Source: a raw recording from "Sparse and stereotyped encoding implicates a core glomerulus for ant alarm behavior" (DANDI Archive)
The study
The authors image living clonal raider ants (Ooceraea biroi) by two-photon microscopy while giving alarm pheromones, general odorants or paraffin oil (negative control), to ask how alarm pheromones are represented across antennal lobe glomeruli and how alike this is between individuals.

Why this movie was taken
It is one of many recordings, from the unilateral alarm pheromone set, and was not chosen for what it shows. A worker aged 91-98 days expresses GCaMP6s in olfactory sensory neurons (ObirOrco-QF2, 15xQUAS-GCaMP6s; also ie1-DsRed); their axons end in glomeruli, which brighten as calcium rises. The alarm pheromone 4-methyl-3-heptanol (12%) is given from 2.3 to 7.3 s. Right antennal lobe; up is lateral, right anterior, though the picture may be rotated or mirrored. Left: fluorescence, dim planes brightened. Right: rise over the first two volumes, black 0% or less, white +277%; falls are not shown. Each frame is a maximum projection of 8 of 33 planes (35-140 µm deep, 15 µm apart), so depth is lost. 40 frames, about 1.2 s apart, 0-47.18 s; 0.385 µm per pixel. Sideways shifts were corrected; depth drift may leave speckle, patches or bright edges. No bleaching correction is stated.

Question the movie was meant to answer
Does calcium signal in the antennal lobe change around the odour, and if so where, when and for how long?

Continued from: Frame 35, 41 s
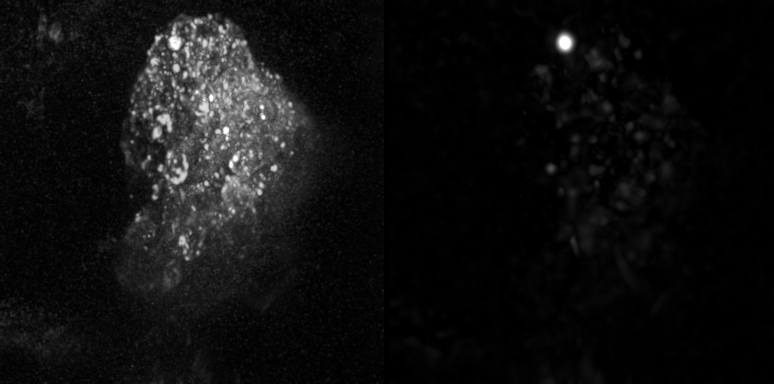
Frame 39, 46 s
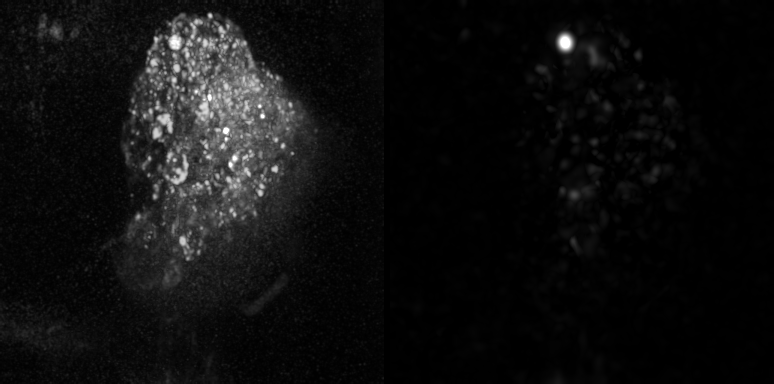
The sensory terminals of the one rounded unit near the lobe's lateral end still hold their high GCaMP6s signal, about 39 s after the pulse and roughly 15 s after reaching white. The raw signal shows no clear decay, so sustained firing or failed calcium clearance still fits better than one brief burst.

The brain slid again around it. The compact spot beside the curved profile weakened at 44 s and was gone by 45 s, while the rod faded and then returned at 46 s to about its starting brightness. Raw GCaMP6s beside the elongated profile dimmed too, which supports my reading of its brightening at 41 s as returning tissue. The unit outlasting these shifts argues against a passing displacement, but not a lasting one.

A small patch medial to the curved profile strengthened from 44 to 46 s, as the rod changed, so movement probably explains it.

The oval patch has almost completed its slow decline, to about 15%. It remains the only site whose rise began around the end of the pulse and then ran smoothly, so it is the best candidate for an odour response; the lobe's strongest rise came too late to assign to the alarm pheromone.

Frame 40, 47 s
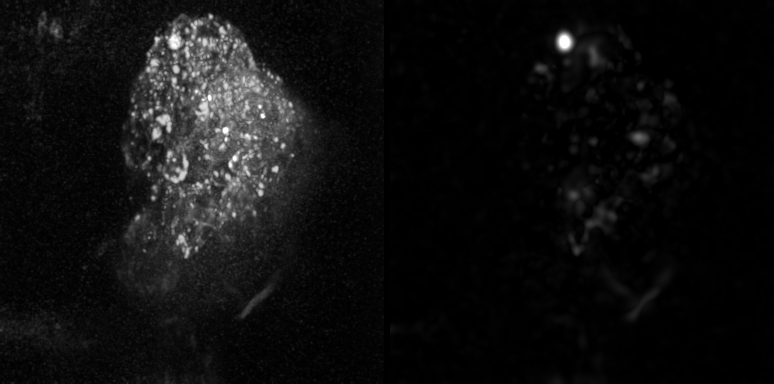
The brain has probably slid again into the position seen at 16 and 27 s, rather than the sensory terminals receiving new input. V-shaped bands have returned beyond the medial part of the lobe, and the patch with a tapering tail has reappeared in its medial half. The two have now recurred together several times, more faintly at 22, 36 and 40 s, which strongly favours displaced tissue. Another patch midway along the lobe also rose in this volume; local calcium is possible, but its timing favours movement and the recording ends before persistence can be tested.

The rounded unit near the lateral end survives this shift too, still white in the change map and bright in raw GCaMP6s about 40 s after the pulse. Sustained firing or failed calcium clearance in one small glomerulus or swollen terminal remains likely, with lasting displacement not excluded.

The oval patch, now near 17%, completes the movie's one time course that fits the odour: a rise from about 7 s, a plateau to 27 s and a slow decline. In another trial of the same pheromone in this ant, a patch at the matching site followed almost the same course. The movie thus shows a probable sparse response to 4-methyl-3-heptanol, though movement and the gaps between planes could hide others.

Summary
Olfactory sensory neurons carry receptor-Orco input from the antenna to glomeruli in the antennal lobe, where GCaMP6s reports calcium entering their axon terminals. At 0 s the terminals were at rest, with a bright baseline pattern. An arched rise at 5 s had vanished by 6 s, probably through brain movement. From about 7 s, as the pheromone pulse (2.3-7.3 s) ended, an oval patch about 5 by 7 µm near the labelled anterior margin brightened. It held at roughly 50% above baseline until 27 s, fell to half of this by 35 s and was near 17% at 47 s, while its neighbours flickered with movement. At 8-10 s, and again near 13 and 18-19 s, a cluster of rounded units in the middle of the lobe brightened, but neighbouring tissue often shifted with it. At 28 s a rounded unit about 5 µm across appeared near the lateral end. It saturated the change map by 31 s and remained bright at 47 s. Prolonged calcium elevation in one very small glomerulus or swollen terminal is likely, though lasting displacement of a bright body is possible.

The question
Probably yes: calcium signal changes around the odour, at one small site. The oval patch begins to rise at about 7 s, is near its plateau by 8-11 s and outlasts the pulse by more than 20 s. In another trial of the same pheromone in this ant, a patch at the matching site had nearly the same time course (correlation 0.92). With 6-methyl-5-hepten-2-one, other units in this ant brightened from about 8-11 s and stayed bright, so late, lasting responses are not unusual in this preparation. A related study also measured peaks at volumes 9-14 and found alarm pheromone responses sparse among about 500 glomeruli [PMC11265976]. No paraffin oil trial was compared, so a response to the air switch is not excluded. The cluster is less certain: its region also brightened too early for odour in the other trial. The strongest rise, the lateral unit from 28 s, begins about 21 s after the pulse and cannot be assigned to the odour. Broad recruitment is not visible, although weak responses, decreases or activity between planes could be missed.

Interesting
First, the oval patch keeps a raised signal long after the pulse. Lingering odour, slow receptor deactivation or sustained firing could explain this. I am fairly confident of the time course because it recurs, less so of the cause. Measuring odour at the antenna, with pulses of different lengths and paraffin oil trials, would separate these.

Second, the lateral unit climbs over several volumes at constant size, then stays bright for at least 15 s without a similar rise beside it. This could be sustained firing of one receptor class, or calcium overload in a damaged terminal. I am fairly confident of the brightening, but not of its cause. A squared patch and a soft medial patch also appeared at 27-29 s, so a lasting shift should be tested with finely spaced planes, and ie1-DsRed as a movement control if it labels this tissue.

Third, the rod and V-shaped bands outside the lobe repeatedly come and go, with a medial patch reappearing alongside the bands at 16, 22, 27, 36, 40 and 47 s. Muscle contraction or haemolymph pumping may move the brain between recurring positions. Movement is likely, its source unknown. Simultaneous imaging of body movements, with and without muscle immobilisation, could identify it.

